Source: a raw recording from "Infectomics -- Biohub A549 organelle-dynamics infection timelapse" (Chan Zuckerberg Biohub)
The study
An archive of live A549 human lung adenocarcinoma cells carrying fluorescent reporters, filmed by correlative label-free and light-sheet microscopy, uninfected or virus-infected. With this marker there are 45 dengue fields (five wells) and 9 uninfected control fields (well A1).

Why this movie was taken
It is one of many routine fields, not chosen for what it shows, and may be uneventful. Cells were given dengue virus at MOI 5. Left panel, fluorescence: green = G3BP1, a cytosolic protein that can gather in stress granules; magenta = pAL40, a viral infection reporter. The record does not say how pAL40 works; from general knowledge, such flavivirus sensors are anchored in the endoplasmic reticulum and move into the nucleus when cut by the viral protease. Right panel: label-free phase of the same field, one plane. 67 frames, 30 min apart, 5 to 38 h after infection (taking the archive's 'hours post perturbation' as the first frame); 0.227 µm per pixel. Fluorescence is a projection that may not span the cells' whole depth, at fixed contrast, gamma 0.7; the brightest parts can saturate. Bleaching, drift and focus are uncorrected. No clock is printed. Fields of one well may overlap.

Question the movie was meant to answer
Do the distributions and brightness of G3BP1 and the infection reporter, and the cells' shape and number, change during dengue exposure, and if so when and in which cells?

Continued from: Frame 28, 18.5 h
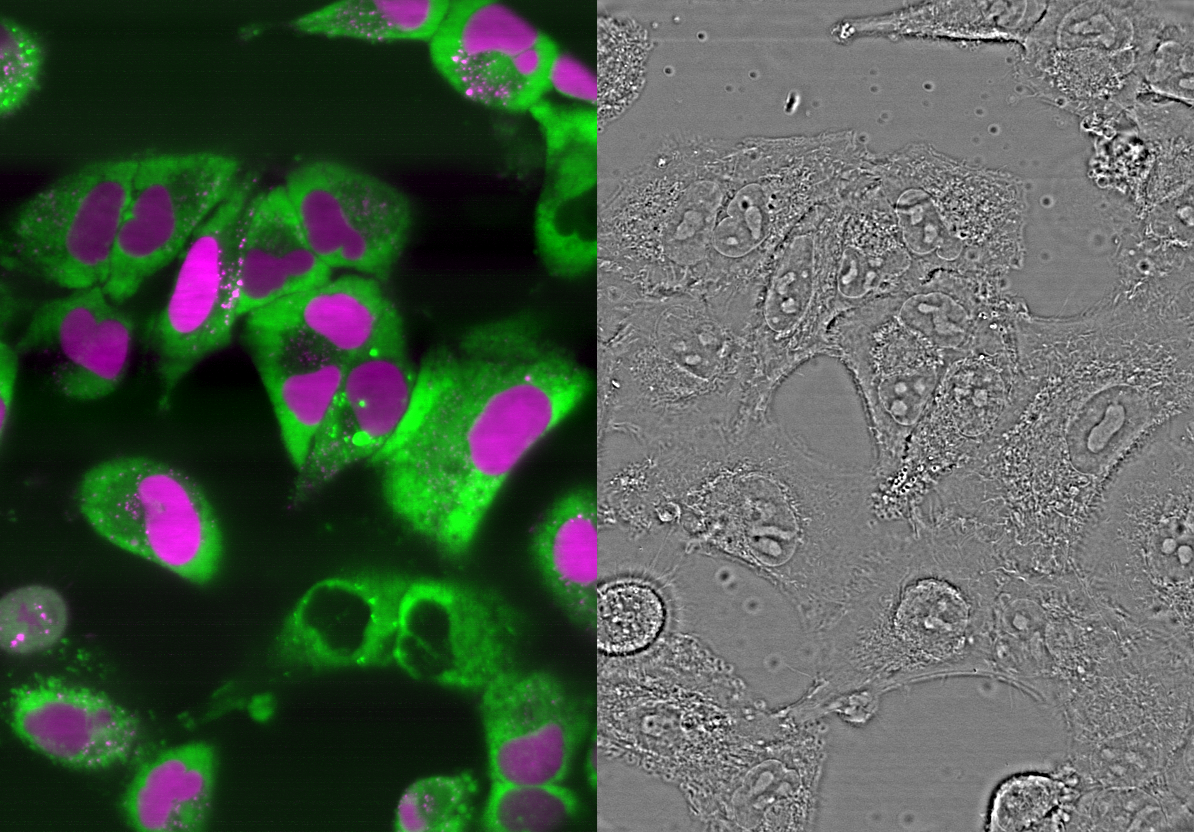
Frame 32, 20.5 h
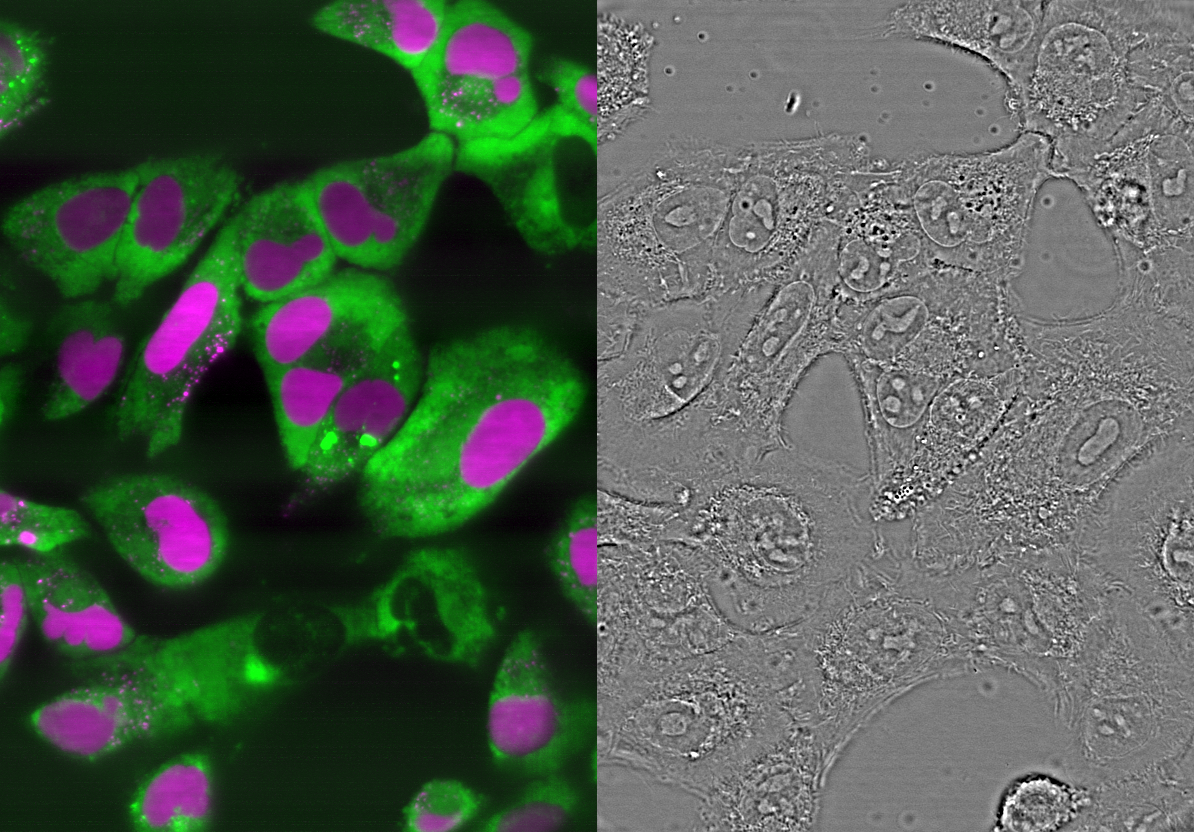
The left-edge cell completes mitosis and restores a nuclear reporter pool quickly. By 19.0 h the rounded cell has given way to separate bodies with pAL40-filled nuclei; one spreads while its nucleus becomes lobed. Rapid import of already released fragment explains this better than a sudden burst of new protease activity, and nuclear pAL40 has not prevented division.

In the right cell of the central pair, the scattered G3BP1 foci gather into two large ones by 20.5 h. The breakup at 18.5 h was therefore part of continuing rearrangement rather than final dissolution.

The left G3BP1-rich cell below the centre flattens and extends leftward while most of its perinuclear foci disappear, consistent with a brief response. A broad G3BP1 patch grows beside its nucleus from 19.5 h; this could be condensation or locally thick cytoplasm. Its nucleus still lacks pAL40. Elsewhere, the upper row reaches toward the upper-right group and makes contact by 20.5 h, so cells with nuclear pAL40 remain motile.

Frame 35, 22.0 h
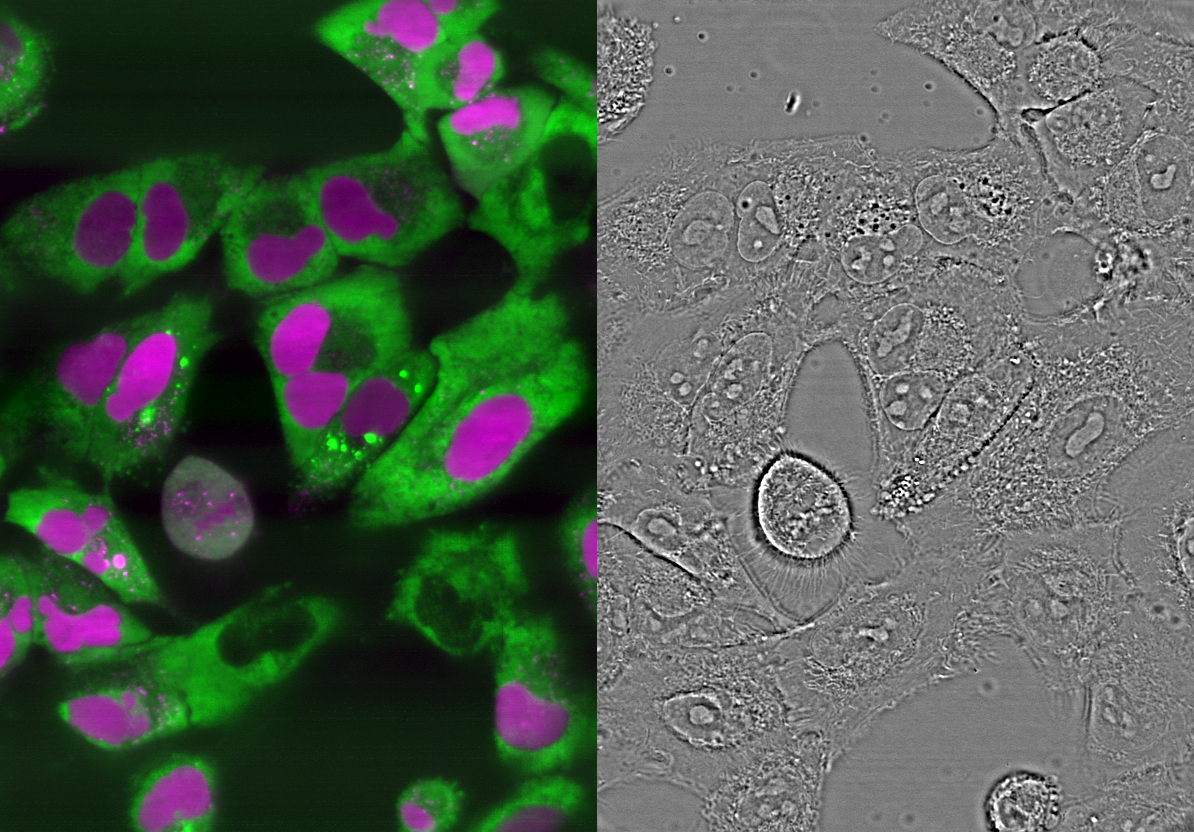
The large right-hand cell mounts a strikingly brief stress-granule response: its G3BP1 is smooth at 21.0 h, condenses into dozens of foci throughout the cytoplasm by 21.5 h, and is smooth again by 22.0 h. Its nuclear pAL40 stays high, so probable protease activity does not prevent condensation. In hepatitis C-infected, interferon-treated liver cells, granules come and go as eIF2α phosphorylation stalls translation and GADD34 reverses it (PMC4996823); a similar pulse is plausible here. The cell left of the central gap gains foci by 21.5 h but keeps several at 22.0 h, while the right cell of the central pair adds small foci around its persistent large ones.

Mitosis also continues despite strong nuclear pAL40. An upper-right cell mixes both reporters at 21.0 h, constricts by 21.5 h, and has two daughters with refilled nuclei by 22.0 h. The formerly elongated cell, now compact below the gap, rounds by 22.0 h, with a plate-like chromosome zone and retraction fibres. The G3BP1 patch noted at 20.5 h has dispersed, favouring thick cytoplasm or transient condensation.

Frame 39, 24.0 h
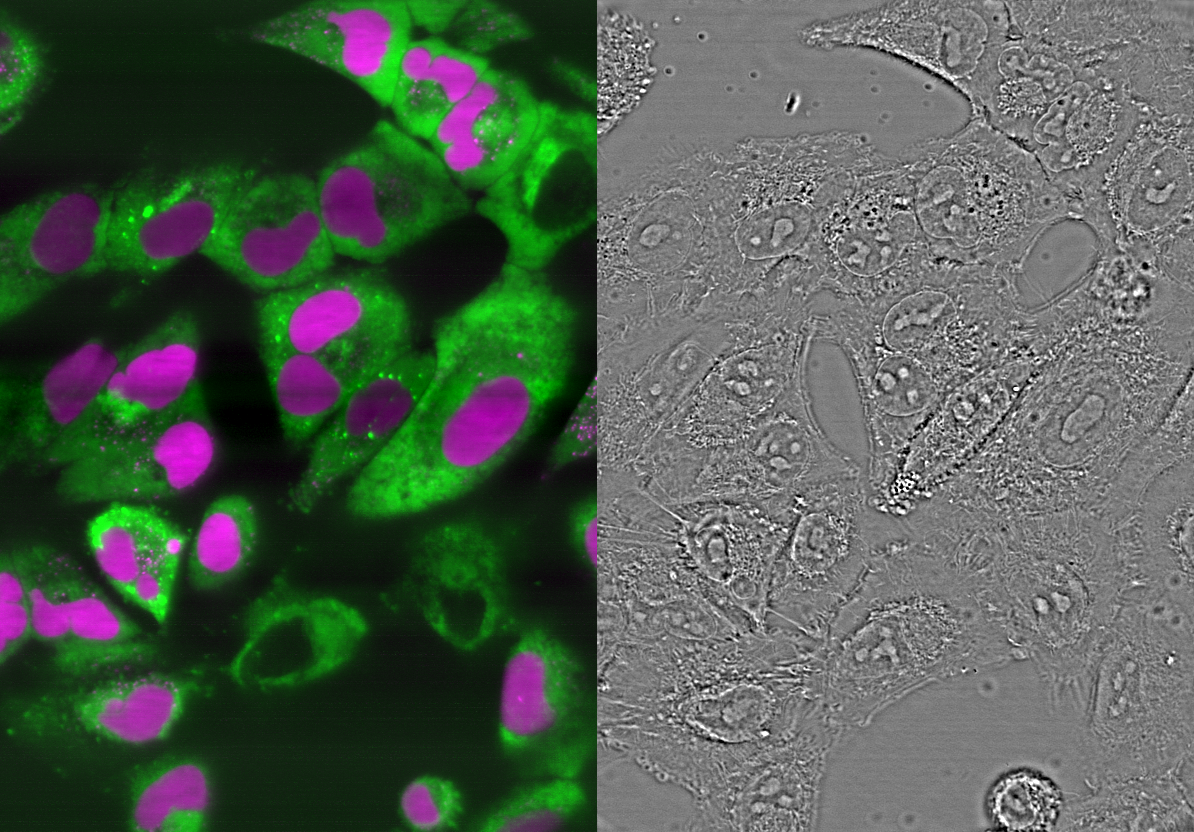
The formerly elongated cell completes mitosis, giving the clearest timing yet for reporter import. At 22.5 h its two daughters have only partly filled nuclei, with pAL40 still mixed into the cytosol; by 23.0 h the nuclei are bright and the cytosol has largely cleared. Already released fragment is thus probably re-imported within about half an hour. The upper daughter spreads against the cell left of the central gap, while the lower stays compact.

G3BP1 condensation remains asynchronous. The right cell of the upper-left pair forms foci by 23.0 h and keeps them, despite modest nuclear pAL40, and the binucleate cell gains small ones by 24.0 h. The right cell of the central pair instead goes from many foci at 22.5 h to a few small ones, its condensates apparently dissolving, and in the cell left of the central gap foci give way to a diffuse perinuclear patch.

A lower-left cell with a fragmented nucleus gains foci by 23.5 h, then contracts, leaving retraction fibres. Stress or early death is possible, but it is not blebbing.

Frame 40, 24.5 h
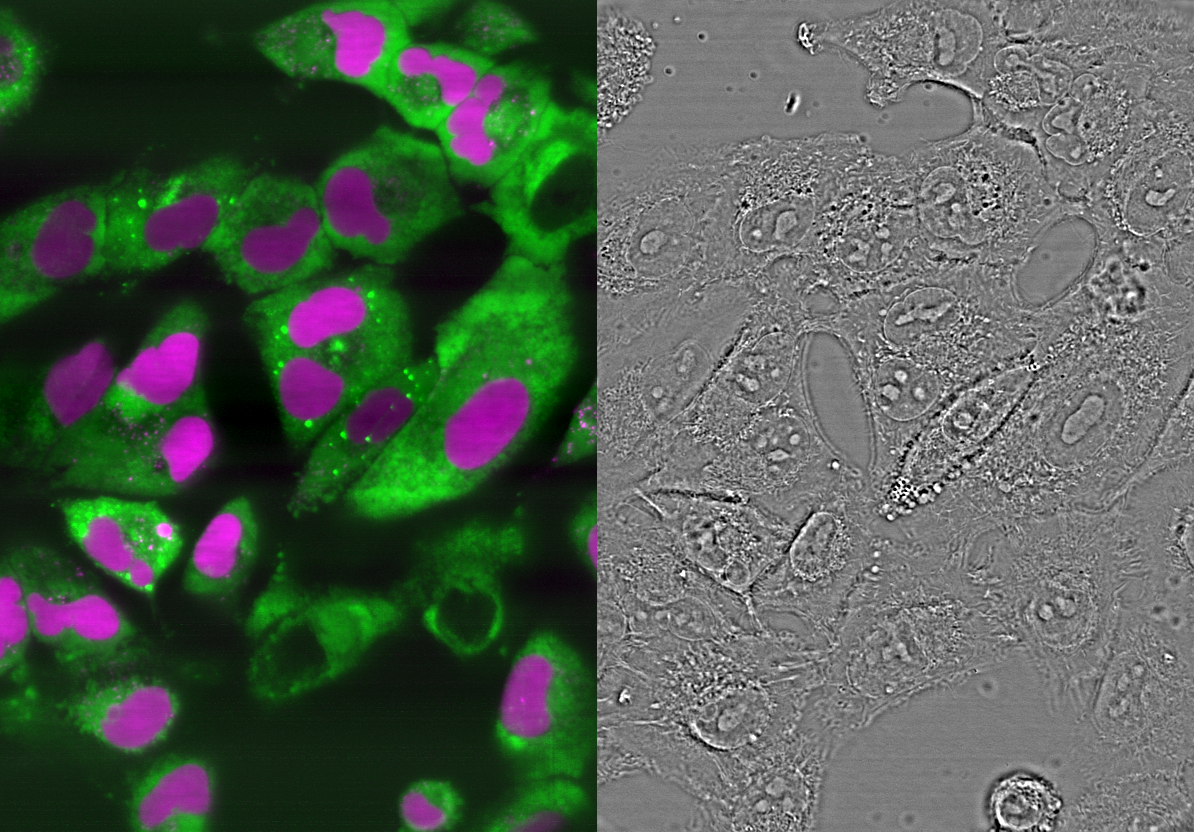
G3BP1 condensates are growing again in two neighbouring cells. The binucleate cell had mostly small peripheral foci at 24.0 h; now it has larger ones, including one between its nuclei and one below the lower nucleus. Fusion and fresh recruitment of G3BP1 could both contribute, and half-hour sampling cannot separate them. In the right cell of the central pair, foci are brighter and slightly more numerous around the nucleus, so the dissolution I described at 24.0 h was only a partial lull, probably in a prolonged stress response.

The lower-left cell with the fragmented nucleus broadens instead of collapsing, and its G3BP1 gathers into coarser clumps near the edge. It remains attached without overt blebbing, so death is not yet established. Its bright, round pAL40 body overlaps G3BP1 and could be a reporter aggregate or a damaged micronucleus.

The left G3BP1-rich cell below the centre spreads further, yet both cells' nuclei still lack pAL40.

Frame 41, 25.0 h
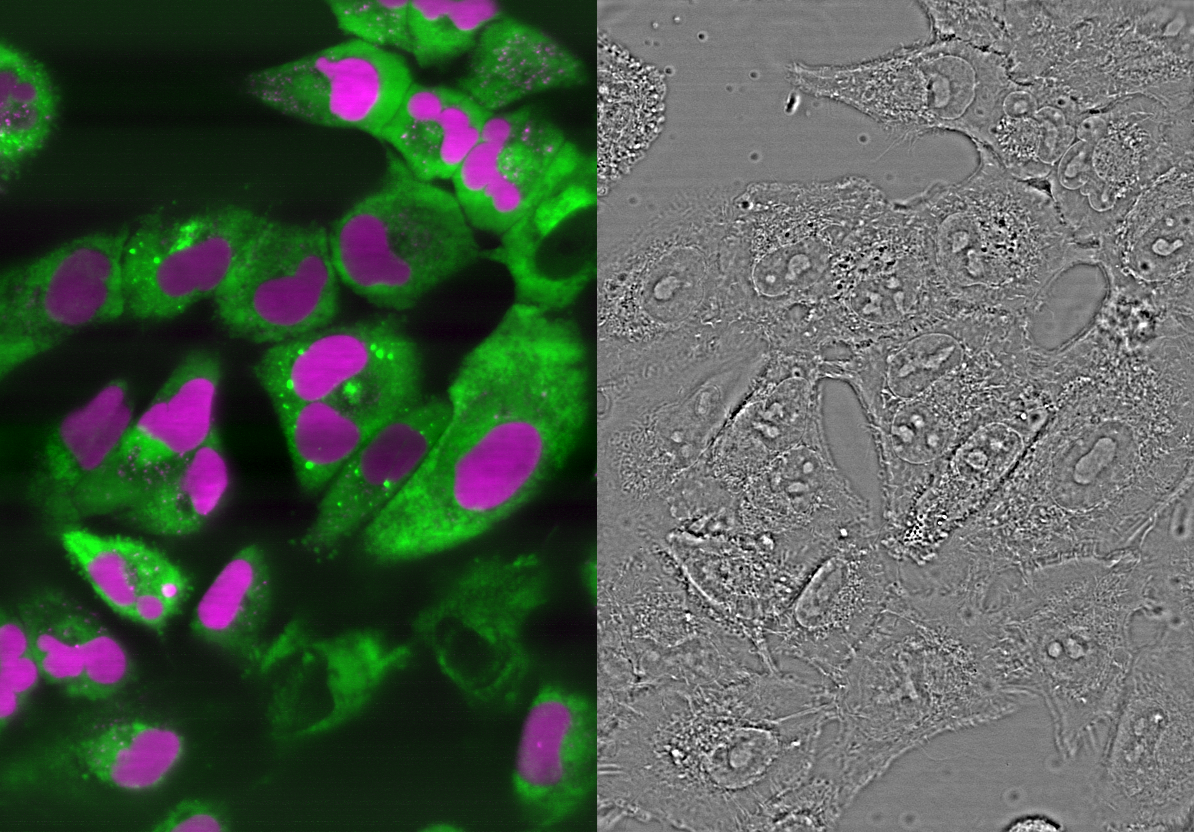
The stress response is moving in opposite directions in neighbouring cells, so G3BP1 assembly seems to be set inside each cell rather than by a shared cue. In the binucleate cell it continues: a row of distinct foci lies beside the upper nucleus, and the condensate between the nuclei has grown into an irregular cluster, perhaps small granules docking before they fuse. In the right cell of the central pair, foci near the upper end of the nucleus shrink or vanish while one at its lower edge persists, another partial lull.

The lower-left cell with the fragmented nucleus loses most of its coarse G3BP1 clumps but narrows again, with fine projections along its margin. It remains attached without overt blebbing, so losing clumps could mean recovery or a failing cell drawing in. Its round pAL40 body persists beside a smaller nuclear fragment.

The right G3BP1-rich cell below the centre loses its bright perinuclear rim as it flattens, probably through thinning cytoplasm; both cells' nuclei still lack pAL40. The whole field shifted together, so that displacement is not migration.

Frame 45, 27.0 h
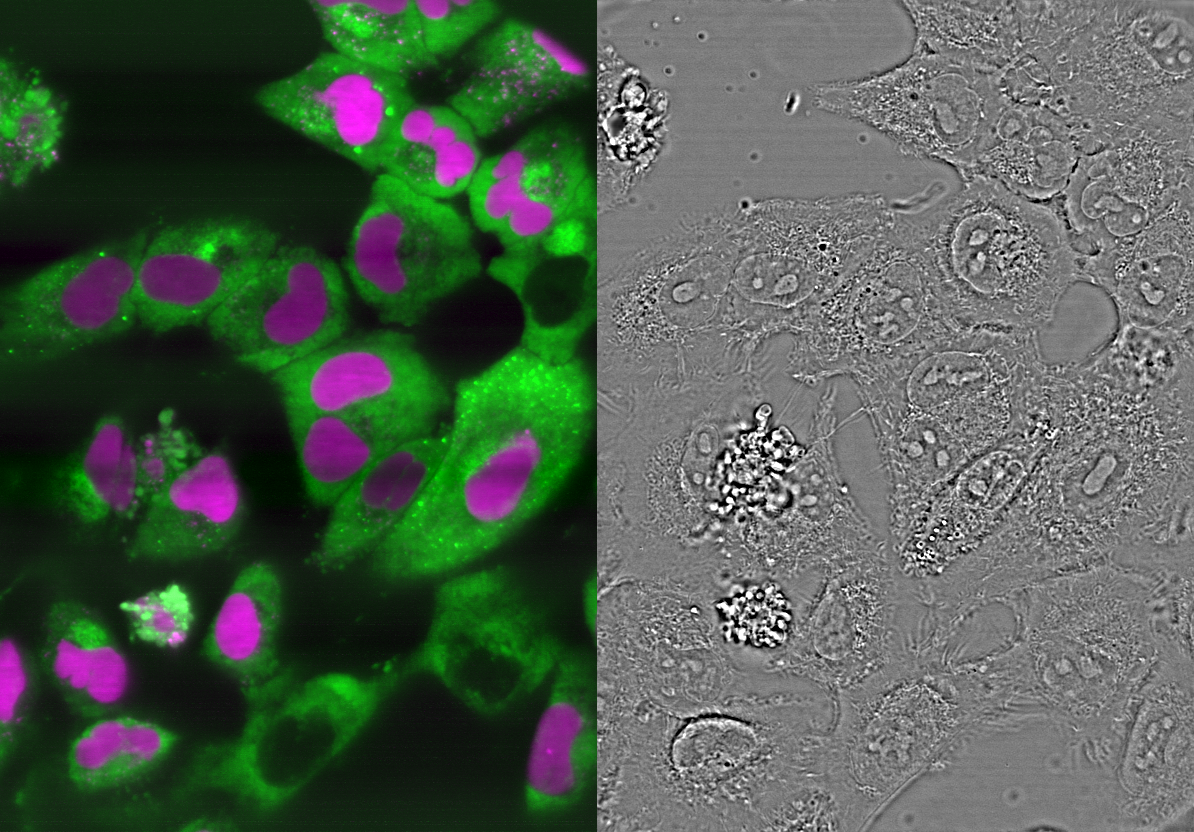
Three cells die here within two hours. Two had strong nuclear pAL40 and the third, at the edge, a weaker signal, so dengue-driven death is plausible, though most pAL40-positive neighbours survive. The lower-left cell with the fragmented nucleus contracts by 26.0 h, blebs all over by 26.5 h, then shrinks to a compact cluster, so its earlier loss of G3BP1 clumps was not recovery. The cell at the upper-left edge blebs from 26.0 h and retracts onto spikes. The cell left of the central gap, one of the most strongly pAL40-positive, goes from attached to a blebbed cluster between 26.5 and 27.0 h; its granules of 21.5 to 23.5 h had faded first to a patch, then to nearly smooth cytosol. The daughter of the elongated cell pressed against it survives. Blebbing and fragmentation suggest apoptosis, but no caspase marker confirms it.

Survivors keep cycling G3BP1. The binucleate cell's foci coarsen into a few by 26.0 h, then dissolve by 26.5 h, probably as translation recovers. The large right-hand cell, smooth at 26.5 h, fills with fine foci by 27.0 h, a second pulse after 21.5 h. Granules therefore do not by themselves predict death.

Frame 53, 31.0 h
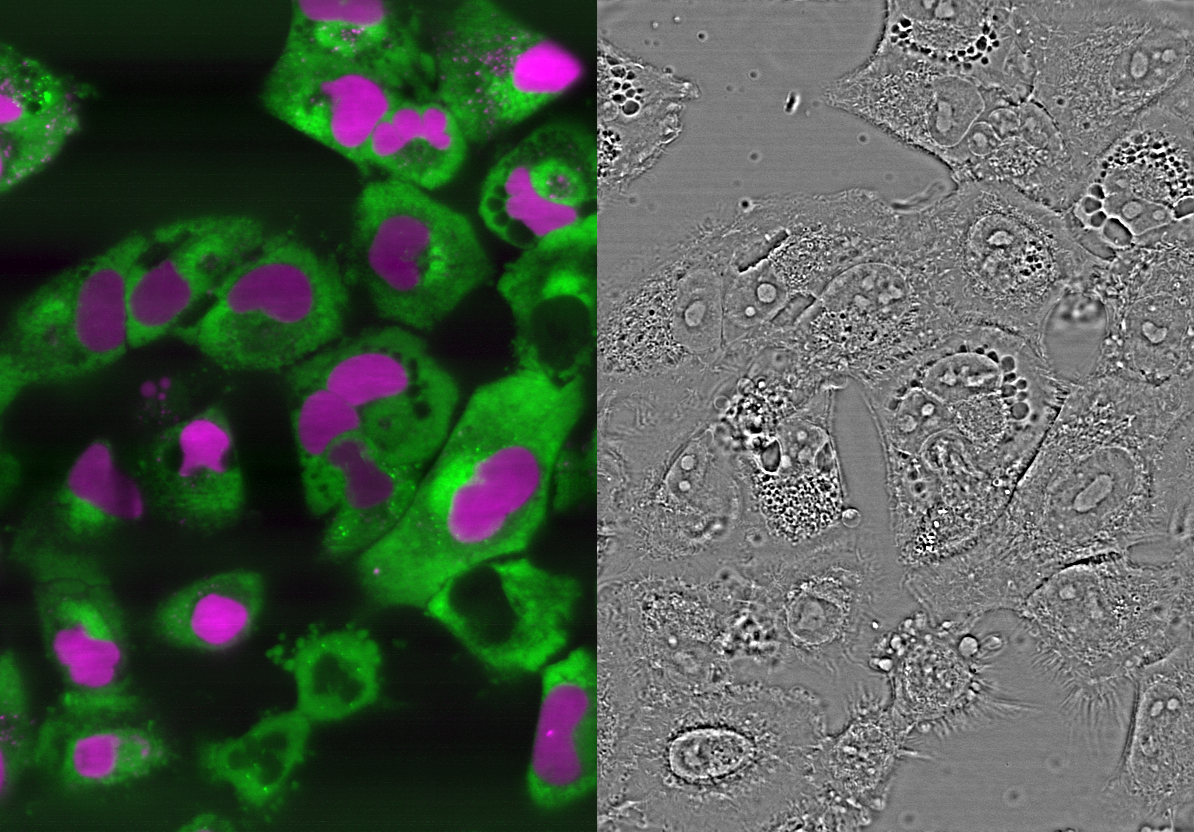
Several pAL40-positive cells become vacuolated, a new sign of strain on their membrane systems. Round, G3BP1-free compartments appear in the binucleate cell by 29.0 h, enlarge and indent its nuclei by 29.5 h, then decline by 31.0 h. The lobed-nucleus cell at the upper right and the survivor left of the central gap follow. Related flaviviruses such as Zika cause ER-derived vacuoles, so viral ER remodelling is plausible; swollen endosomes are not excluded.

The left G3BP1-rich cell below the centre forms foci by 27.5 h, rounds with them dissolved by 29.0 h around a metaphase-like plate, and yields two daughters by 31.0 h, their nuclei without pAL40. Mitotic entry probably dissolved its granules.

The large right-hand cell's second G3BP1 pulse coarsens and clears only by 30.5–31.0 h, far longer than its first. The two lower corpses lose their G3BP1, consistent with membrane rupture.

